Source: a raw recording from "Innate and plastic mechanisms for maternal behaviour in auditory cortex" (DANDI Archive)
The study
Mouse pups away from the nest emit ultrasonic distress calls, and virgin females can come to retrieve them while co-housed with a mother and litter. The authors imaged calcium in excitatory or inhibitory neurons of the auditory cortex of female mice during pure tones, recorded pup calls, and calls morphed to be faster or slower, asking how much sensitivity to pup calls is innate and how experience and oxytocin shape it.

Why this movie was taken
It is one of many recordings, made before and during co-housing to compare responses across call tempos. Mouse NV39 (C57BL/6) was a co-housed virgin, tested for retrieval every 12 hours and imaged here after she had begun to retrieve. Calls with altered inter-syllable intervals were played; the session label includes j1a, listed as a non-prototype call. Sound times are not stored. One grey panel shows in vivo two-photon imaging of a calcium indicator (type not recorded) in excitatory neurons; a cell brightens as calcium rises with firing. This is an excerpt (raw frames 1547-1780 of 2020), 59.14 s at about 3.9 frames per second, with a 3-frame (0.8 s) running mean, light smoothing and fixed contrast. No motion or bleaching correction; scale not recorded; possibly rotated or mirrored.

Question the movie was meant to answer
Does calcium change in excitatory auditory cortex neurons while tempo-morphed pup calls are played, and if so in which cells and when?

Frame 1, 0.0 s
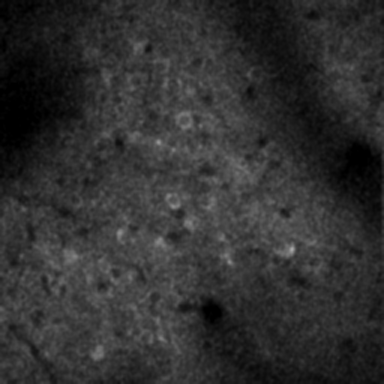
This is a patch of auditory cortex in a living female mouse, where excitatory neurons expressing a calcium indicator sit in a mesh of their own dendrites and axons. Blood vessels cross the tissue: the broad dark bands are probably shadows of surface vessels, and the narrow dark lines and spots smaller vessels or unlabelled cells. When a neuron fires, calcium enters through voltage-gated channels and binds the indicator, so the soma brightens within a fraction of a second and fades over roughly a second or so as calcium is pumped out. Thalamic and cortical inputs drive these cells, while local inhibition usually keeps responses sparse and brief. The experiment asks which of them respond when pup-call syllables come faster or slower than normal, in a virgin that has begun retrieving pups.

At this moment the population looks mostly quiet. Most somata barely stand out from the diffuse neuropil glow, and several appear as thin rings around dark nuclei, as expected when indicator is kept out of the nucleus. A few somata are brighter, including a crescent-shaped one and a filled one far from it, but one frame cannot separate recent firing from strong expression or high resting calcium. Their later rise or fall will decide.

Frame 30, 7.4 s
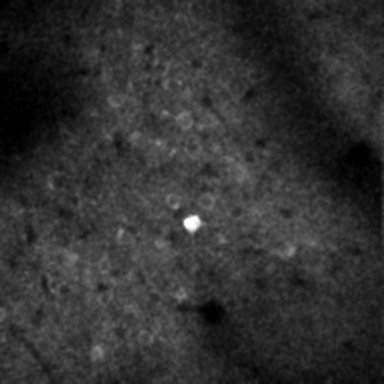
One excitatory neuron has fired strongly, probably in a burst, while nearly all its neighbours stayed quiet. Its soma was only a faint patch for the first few seconds, then rose between 4.9 and 6.1 s to saturate the display, and at 7.4 s it is still very bright. Adjacent ring-shaped cells kept their place and brightness, so focus shift alone cannot explain so large a rise.

A thin process below the soma lit up with it and is already fainter. Dendrites usually clear calcium faster than somata, having more membrane per volume. Short bright segments flashed nearby at 4.9 s and were gone by 6.1 s; these may be dendrites of another active cell crossing the plane.

The crescent-shaped cell shows no clear transient, favouring high baseline. The filled one vanished and returned, probably through small focus drift. Such sparse firing fits strong local inhibition, but without sound times it could be call-evoked or spontaneous.

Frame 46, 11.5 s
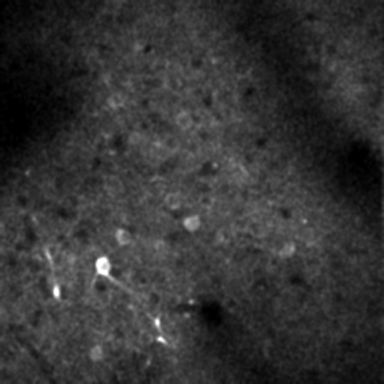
A second excitatory neuron, down and to one side of the first, has now fired strongly. Its soma was indistinct until a faint patch appeared at 10.8 s, and by 11.5 s it saturates the display around a dimmer nucleus. Calcium also fills a thick process leaving the soma and a thinner one, probably dendrites invaded by backpropagating spikes. Bright spots further along the thick process may belong to the same dendrite, while the bright segments on the other side of the soma could come from another coactive cell. A small ring-shaped cell next to it nearly doubled its signal over the same second, so it may have been recruited with it. Nearby rings blurred and the filled cell reappeared, so the focal plane shifted and may exaggerate these rises.

The first neuron is still bright, but its decline was not smooth: its signal fell until 8.2 s, rose by about a fifth until 9.0 s, then fell again. A second, smaller burst probably prolonged it, although focus could contribute and a large calcium load would also slow recovery. Brief flashes in fine processes at 8.2–9.5 s had no matching somatic rise. The bursts of the two bright neurons were staggered, not synchronous, and their link to calls is unknown.

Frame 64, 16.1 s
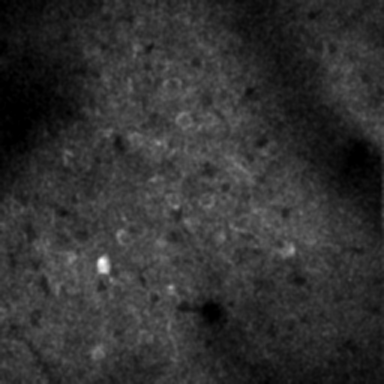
The second neuron has fired twice. Its first calcium transient fell by more than half by 13.1 s, then the soma saturated the display again at 13.8 s and two processes refilled, probably as backpropagating spikes opened their calcium channels. Those processes had nearly cleared by 15.4 s, while the soma is still bright at 16.1 s. Most neighbours showed no matching jump at 13.8 s, so a new burst explains this better than focus drift. The small ring-shaped cell beside it did brighten a little with this burst too, less than with the first, so weak shared input is possible but focus or scattered light could account for it.

The bright segments beside this cell and the spots farther along its process faded by 13.1 s and did not flare again with the second burst. That favours another cell's dendrites, or a local dendritic event, over my suggestion that the spots belonged to this dendrite.

The first neuron has finally sunk to a faint patch, after rebrightening by about half between 12.3 and 13.1 s. Such repeated small rises suggest that extra spikes, more than slow clearance, kept it loaded, with refocusing perhaps adding to this one because its dark nucleus also sharpened. Repeated firing could follow successive syllables or be spontaneous.

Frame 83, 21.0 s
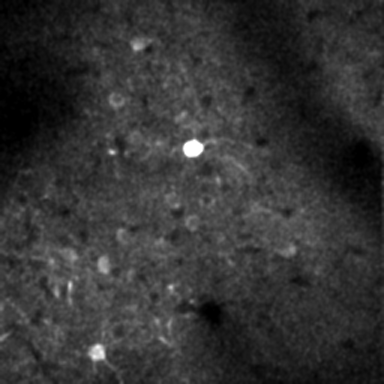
Several excitatory neurons have now fired within a few seconds, so activity is spreading to more cells while staying sparse. By 17.7 s a triangular soma near the upper edge and the roots of its processes had filled with calcium; it lost about half its signal by 19 s and rebounded slightly near 19.7 s. A rounder cell deeper in the field, only a faint ring at 17.7 s, saturated the display by 18.4 s. It dimmed at 20.2 s, when its nucleus showed dark again, and refilled by 21.0 s with a process lit beside it, which suggests repeated bursts. The second neuron brightened again from 18.4 s to a peak near 19.2 s, probably a third burst, and the filled soma at the lower edge more than doubled its signal over the same second. Four cells therefore rose between 17.2 and 19.2 s.

At 21.0 s the rounder cell's new rise coincides with a larger one in that lower-edge soma, whose process also lit, and with short neurite segments around it. Some rings sharpened while others blurred, so focus drift contributes, but the triangular cell and the second neuron dimmed. A shared input, perhaps a call, or spontaneous network activity could explain this clustering.

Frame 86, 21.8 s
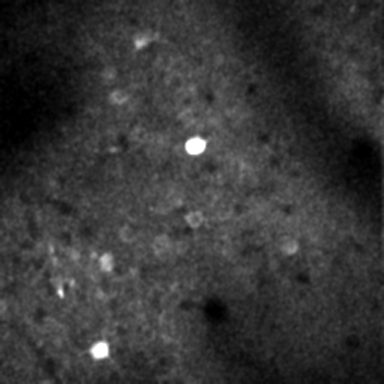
The two most recently active neurons still hold high somatic calcium, but no further neuron clearly joins them. The lower-edge soma, which still had uneven brightness at 21.2 s, filled to saturation by 21.5 s and stayed there, so its calcium probably kept climbing through continued spikes or slow indicator binding. The rounder cell stays saturated, which hides any further rise or the start of decay.

Their nearby processes faded over the same 0.8 s. Faster dendritic clearance may contribute, but the plane also moved: the whole field shifted slightly, some rings sharpened, and a faint new ring appeared between cells. Two neighbouring bright segments traded brightness, one fading as the other grew, as oblique dendrites would when the focal plane slides along them. The short segments I linked to the burst at 21.0 s are therefore weaker evidence of shared activity than I suggested. Focus may also exaggerate the lower soma's rise.

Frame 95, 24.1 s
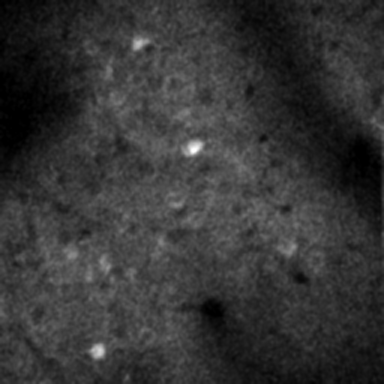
The two neurons that rose together are now clearing calcium, on different schedules. The lower-edge soma stayed saturated until about 22.5 s, dropped by 23.0 s and is still above its surroundings. The rounder cell held saturation about a second longer, and its darker interior only began to show at 23.6 s. Calcium is probably being pumped out of both as firing stops, with the rounder cell having taken on more calcium or fired longer; a shared trigger, if there was one, need not produce equal bursts.

The faint ring now marking the first neuron's place, and its thin process, blurred by 22.5 s, partly sharpened by 23.6 s and blurred again, so the plane is wandering. Because both active somata were already dimmer when that ring had returned, focus alone does not explain their decline, though it may exaggerate the last drop. The short bright segments vanished during the first blur, leaving their activity uncertain. The triangular neuron brightened by about half between 22.0 and 22.5 s and had sunk back by 24.1 s. A small burst would fit, but with the plane moving at that moment refocusing is an equal candidate.

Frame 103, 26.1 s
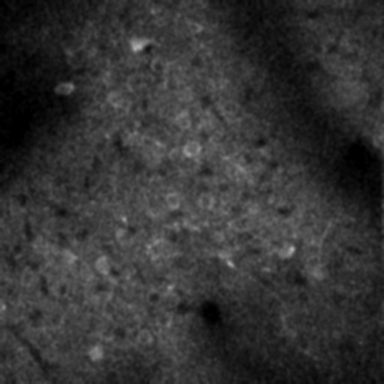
The rounder neuron has returned most of the way to rest as calcium left its cytoplasm, probably because firing stopped and pumps caught up. Its soma lost saturation between 24.3 and 24.8 s, stayed moderately filled until 25.3 s, then showed a thin ring around a dark nucleus by 26.1 s, much as before its bursts. Neighbouring rings sharpened at the end, so blur does not explain the loss, though a plane now crossing the nucleus may exaggerate it.

The lower-edge soma stayed fairly bright until 25.3 s and faded by 25.9 s. I was wrong to imply it would clear first; focus drift may have contributed to its earlier drop, or further spikes delayed its recovery.

An oval soma in the vessel shadow, the bright edge of the crescent-shaped cell, and short neurite segments beside it emerged at 25.9–26.1 s, just as many quiet rings came into focus. These are probably structures entering the plane, so I would not count them as new firing without a later decay.

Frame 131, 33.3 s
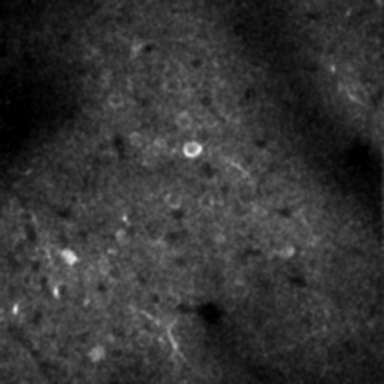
An angular excitatory neuron, only a faint patch until about 28.0 s, fired strongly and took on a large calcium load, and as it was recovering the rounder cell fired again. The angular soma and the roots of its processes lit by 28.4 s and stayed saturated through 31.0 s, probably from sustained spiking. By 33.3 s its process roots had faded while the soma was still moderately bright. The rounder cell, lost to view around 32.0 s, returned at 33.3 s far brighter than when it had faded, its calcium signal ringing a dark nucleus. Nearby rings stayed faint, so refocusing alone does not explain it.

The lower-edge soma also more than doubled its signal between 27.1 and 27.9 s, with a process lit, and rose again to a smaller peak near 32.4 s, so it probably fired twice more. The second neuron brightened slightly at 27.4 s, which focus could explain.

A branching process near the lower vessel lit from about 29.6 s, faded and reappeared at 33.3 s, probably a dendrite whose soma lies outside the plane; a separate forked process at the field's edge had flashed near 28.2 s. A compact spot brightened at 27.4 and 32.0 s, fading over about two seconds each time; calcium entry or drift could explain both. Firing remains sparse and staggered, with no known link to calls.

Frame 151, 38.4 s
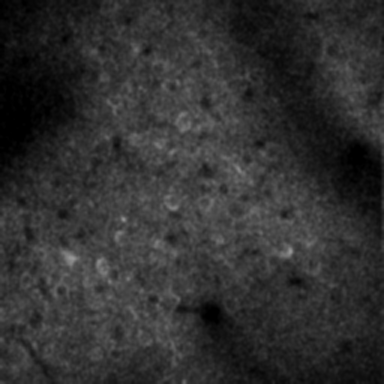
The population is falling back toward rest, with calcium clearing from the cells that had just fired. The rounder neuron dimmed steadily from 33.3 s to a faint ring by 35.8 s and was indistinct at 36.6 s, a single transient of about two seconds. The angular neuron, which took on a larger load, is slower: it dropped most by 35.8 s and is still slightly bright at 38.4 s. The branching process near the lower vessel had nearly emptied by 35.1 s.

The second neuron, which fired repeatedly earlier and now shows an oval outline beside the angular one, brightened briefly at 36.6 s around a darker nucleus, fell by 37.6 s and partly returned at 38.4 s. The plane at 36.6 s resembled that at 33.3 s, when this cell was only a faint patch, so a small burst is likely. The same match argues that the rounder cell's loss was real decay. The partial return may be refocusing, since small quiet rings nearby sharpened too. One weak, isolated response gives no hint of call timing.

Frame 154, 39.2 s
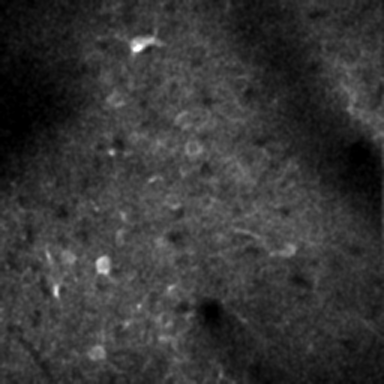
Two excitatory neurons are taking on calcium almost together, ending the lull. The triangular neuron near the upper edge, a faint patch at 38.4 s, rises from 38.7 s until part of its soma saturates the display at 39.2 s, with calcium also in several process roots, probably from backpropagating spikes. The second neuron brightens over the same frames, first around its dark nucleus and then throughout. I therefore misjudged its partial return at 38.4 s as mainly refocusing; it was probably the start of another burst.

The plane is also sliding: one central ring blurs, and the crescent-shaped cell changes outline. Drift could exaggerate both rises and explain the second neuron's lost nucleus, the new lower-edge soma, a faint return of the rounder cell and a compact spot. The bright segments beside the second neuron light again as they did with its first burst near 11.5 s, which makes shared activity there more plausible, although they stayed dim during its burst at 13.8 s. The angular neuron fades further, so brightening is selective. Shared input, perhaps a call, or spontaneous network activity could align the two bursts.

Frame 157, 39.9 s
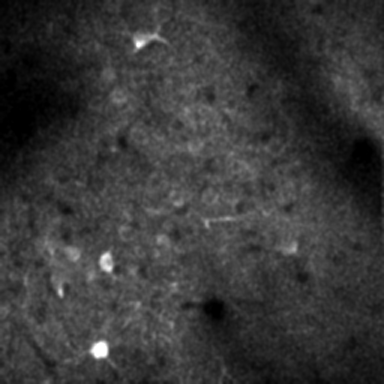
The lower-edge excitatory neuron has now fired strongly, joining the triangular cell and the second neuron in a loose cluster of activity. Its soma climbs from moderate brightness at 39.2 s to full saturation by 39.9 s, and thin processes light on either side of it from 39.4 s, probably dendrites invaded by backpropagating spikes. I was too cautious in suggesting that drift might explain this soma: a rise this large, with no matching jump in quiet cells, points to a real burst, although focus may add to it. The running average also smears a sharp onset into this ramp.

The second neuron holds a high calcium load, with a darker nucleus visible again, while the triangular one dims slightly as its saturated patch shrinks. The plane is still moving: the rounder cell's ring blurs, a compact spot vanishes, and a bent neurite replaces another nearby, so that neurite need not be newly active. This lower-edge cell, which burst near 21 s alongside the rounder cell and near 28 s around the angular cell's onset, again fires close to others. That would fit shared input, but a cell that fires this often will overlap with its neighbours by chance too.

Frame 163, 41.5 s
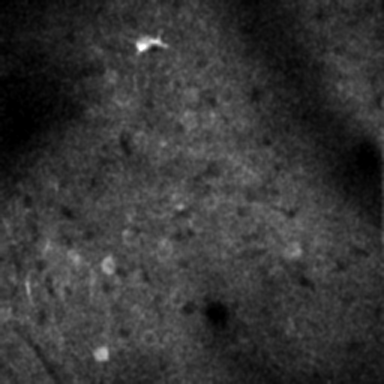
The loose cluster is breaking up: the lower-edge neuron and the second neuron are clearing calcium while the triangular neuron holds or renews its load. The lower-edge cell's thin processes faded first, by about 40.5 s, while its soma stayed saturated; the soma then dimmed steadily from 40.7 s and is only moderately bright at 41.5 s. That order fits quicker dendritic clearance, though fine processes also leave focus easily. The second neuron sank from 40.2 s to a soft ring around its nucleus, so its firing has probably stopped.

The triangular neuron went the other way, dipping until 40.5 s, then brightening in its soma and process roots until about 41.2 s and holding that level at 41.5 s. Further spikes are likely, but the plane is moving and an upward process came and went, so refocusing may contribute. The diverging courses mean any shared input did not impose a common duration of firing.

The bent neurite vanished and another segment appeared near the second neuron's neighbours, probably through the same drift.

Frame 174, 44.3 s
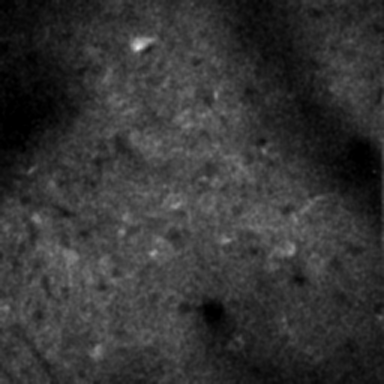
The triangular neuron is clearing calcium while a brighter patch of activity comes and goes around a soma between the lower vessel and the broad vessel shadow, probably the crescent-shaped cell. That soma and branching neurites around it brighten together at 42.5 s, then fade by 43.8 s, which would fit a brief burst with dendritic calcium entry. Drift is a serious alternative, because many small rings blur at the same time.

The triangular soma falls from 42.0 to 43.0 s and partly rebrightens by 44.3 s without its long process, so either new spikes or refocusing could explain the return. The lower-edge soma dips at 42.0 s, nearly doubles its signal by 42.8 s and is faint by 44.3 s; that recovery is probably a second, smaller burst, so its decay was less steady than I implied. The second neuron has sunk into the background.

Two compact spots near the upper vessel shadow light at 42.0 s; one peaks at 42.5 s, then fades. They are probably dendrites crossing the plane, with no soma visibly active beside them.

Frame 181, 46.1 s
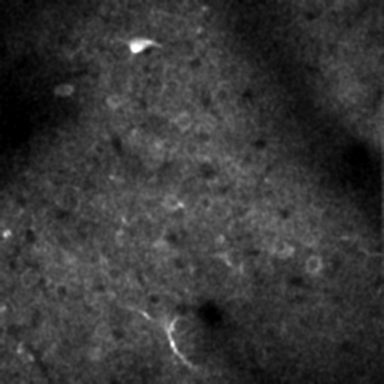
The triangular neuron has fired again, and a branching process beside the lower vessel is taking on calcium shortly after it. The triangular soma brightens from 44.8 s and saturates by 45.6 s, with its tapering process refilled. Its rise begins while small rings are still blurred, so new spikes are likelier than refocusing alone, and its partial return at 44.3 s was probably the start of this burst.

The branching process is faint at 45.6 s and bright along its shaft and fork by 46.1 s. The plane has moved, but quiet rings are already sharp at 45.6 s and barely change as this process climbs, favouring real calcium entry; averaging may smear the rise. It is probably the dendrite that lit near 30 and 33 s, now brighter than then, with its soma still unseen.

The oval soma in the vessel shadow and a ring beside the crescent-shaped cell probably just entered focus. The lower-edge soma has faded. With no sound times, the near-coincidence cannot be tied to a call.

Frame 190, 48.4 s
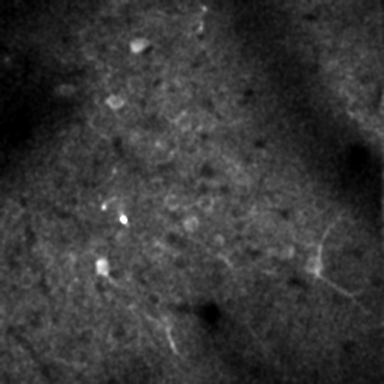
The second neuron, across the branching process from the lower vessel and quiet for several seconds, has fired strongly again while the triangular neuron clears calcium. Its soma was lost in the neuropil at 47.1 s, stands far above it by 47.6 s with calcium in thin processes at its base, and begins to fade by 48.4 s. Some quiet rings sharpened as it appeared, so the plane moved, but none rose comparably, favouring a burst.

The ring beside the crescent-shaped cell brightens at 47.1–47.6 s, so I was wrong to attribute it only to focus. It then softens while two long processes emerge from it, which probably combines dendritic calcium entry with a plane sliding off the nucleus.

The branching process peaks near 46.6–47.1 s, just before this burst, then empties; a faint glow at its fork may be its soma just out of plane. The compact spot seen at 27.4 and 32.0 s climbs to saturation by about 47.6 s and holds, more likely an active dendrite than drift alone. Firing remains staggered.

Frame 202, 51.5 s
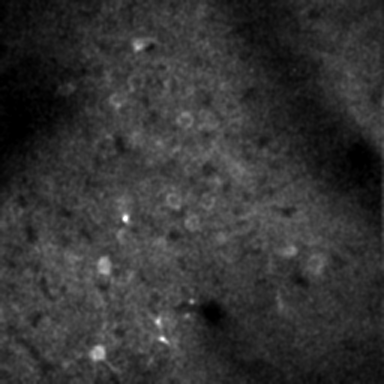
The lower-edge excitatory neuron is taking on calcium again as several others recover. Its soma appears by 50.9 s and is brighter at 51.5 s, with a process lit beside it. Sharpening rings show that the plane moved, but the further rise suggests a new burst. Two bright neurite spots beside the lower vessel appear with it, at the same places as the spots that flashed at 11.5 s with the second neuron and near 31 s; they accompany different cells at different times, so they need not belong to either.

The branching process refilled at 49.4–49.9 s, then faded by 50.4 s, probably from renewed calcium entry with drift contributing.

The ring beside the crescent-shaped cell became sharper and brighter at 49.9–50.4 s as its long processes vanished, supporting a plane sliding back across its nucleus. Its dimming by 51.5 s, while other rings are sharp, probably includes real clearance. A ring-shaped cell near the triangular neuron had also grown bright by 49.4 s and faded by 51.5 s, probably a modest transient.

The second neuron decayed until 50.4 s, then nearly doubled by 51.5 s, more likely a small new burst than refocusing alone. The saturated spot outlasts these somatic transients, suggesting sustained activity or a bright baseline.

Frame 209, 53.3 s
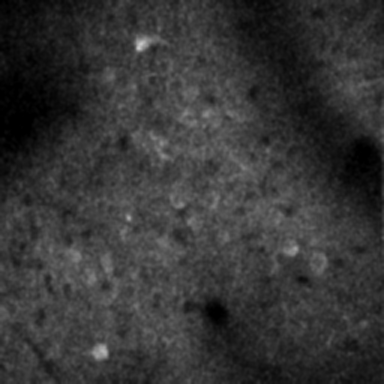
The lower-edge neuron has passed the peak of a renewed burst, and calcium is clearing from most active structures. Its soma brightens until about 52.0–52.2 s and has lost roughly a third of its signal by 53.3 s, whereas its process is lost by 52.2 s. Faster dendritic clearance would fit, with drift contributing. The two neurite spots beside the lower vessel also fade from 51.7 s and vanish by 52.7 s while this soma is still bright, so their link to it remains unproven.

The second neuron sinks to a faint patch. Because the central ring is sharp again at 52.7–53.0 s, blur alone does not explain that loss, and calcium is probably being pumped out. The long-lasting spot dims steadily too, making the bright baseline I suggested less likely than a prolonged dendritic signal, though it may be leaving focus.

The triangular soma brightens modestly near 52.0 s and again by 53.3 s, and its process reappears; weak firing or refocusing could explain this. The crescent-shaped cell's rounder outline and the neurites appearing among central rings probably reflect the moving plane.

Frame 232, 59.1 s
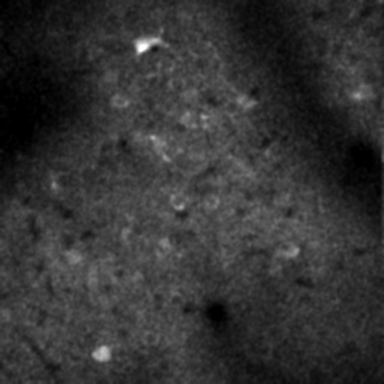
The triangular neuron has fired strongly again and holds a high calcium load, while the lower-edge neuron recovers and then reloads. The triangular soma saturates by 54.0 s, dips, and looks fullest near 55.6 s, just as quiet rings blur, so its modest rise at 53.3 s was probably the start of this burst rather than refocusing. It falls to roughly two thirds of that peak but stays bright through 59.1 s, suggesting repeated spikes. The lower-edge soma fades until about 55.8 s, climbs steeply by 57.1 s and peaks near 57.6 s, probably another burst, and is already declining by 59.1 s.

A compact spot among the central rings flashes at 56.3 s and weakens by 57.1 s, while a curved process near the opposite vessel shadow, which had also flashed near 8 s, is bright from 56.5 to about 58.1 s; both are probably dendrites. At 58.1 s an angular soma with two processes and a pair of neurite segments emerge, then dim, but many rings sharpen too, so focus contributes.

Calcium therefore changes in a sparse, largely staggered subset, with some cells firing repeatedly; without sound times, call tempo cannot be credited.

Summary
Excitatory neurons in auditory cortex combine thalamic and cortical input with local inhibition. Their spikes let in calcium, which the indicator reports before pumps clear it. Here most of the population stayed near rest, and about six somata produced nearly all the large transients. The first neuron burst by about 6 s. The second fired near 11.5, 13.8 and 19 s, weakly at 36.6 s, strongly at 39.5 and 47.9 s, and probably again at 51.5 s. The triangular cell fired at 17.7, 39–41, 45.5 and 54–59 s. The rounder cell fired at 18.4 and 21 s and again at 33.4 s. The lower-edge cell rose near 19, 21.5, 28, 32.4, 40, 42.8, 52 and 57.6 s. The angular cell carried one sustained load from about 28.4 to 31 s. Activity clustered at 17–22 s and 39–41 s, with a lull just before the second cluster. The focal plane wandered throughout, so only large or selective rises are firm.

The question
The movie answers this partly. It shows clearly that calcium changes in a small subset of excitatory neurons during the session. The best evidence is the saturated rounder and lower-edge somata at 21.8 s, against near-rest at 38.4 s, and the triangular neuron at 46.1 s, filled while most of its neighbours stay faint. Such sparseness is usual: in awake rat auditory cortex, sounds drive high firing in fewer than 5% of neurons at any instant [PMC2214813].

It does not show that pup calls caused these changes, or that call tempo mattered. Without sound times, evoked and spontaneous firing look alike. Smoothing blurs onsets, drift clouds small changes, and cells that look silent may have been out of focus.

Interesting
1. A few neurons fired again and again, and clusters formed, but the clustering is not clearly more than chance. Onsets in different cells fell within 1.5 s of each other 27 times, against 23.6 ± 3.5 when each cell's sequence is shifted randomly in time. Repetition is therefore firm and coordination unproven. In another recording of this same field, the first, second, angular and lower-edge cells lit strongly again, the rounder cell did not, and the small ring-shaped cell beside the second neuron lit far more strongly than here, so the active set partly persists and partly changes. Traces aligned to the sounds would show whether calls select its members.

2. A branching process by the lower vessel lit near 30, 33, 46–47 and 49.9 s without a clear soma, and two neurite spots beside it lit together at 11.5 and 51.5 s, and more weakly near 31 s. They could carry backpropagating spikes or local dendritic events. Real calcium entry at 46.1 s is likely, its source unknown. Fast volumetric imaging, or patching the cell during dendritic imaging, would distinguish these.

3. Recovery differed: the first neuron stayed bright for over four seconds, while the second cell's first transient lost half its signal in about a second. The first neuron rebrightened near 9 and 13 s on the way down, so further spikes are the likelier cause, though buffering, indicator level or focus could contribute and confidence is moderate. Simultaneous electrical recording and calcium imaging would compare decay for matched spike counts.

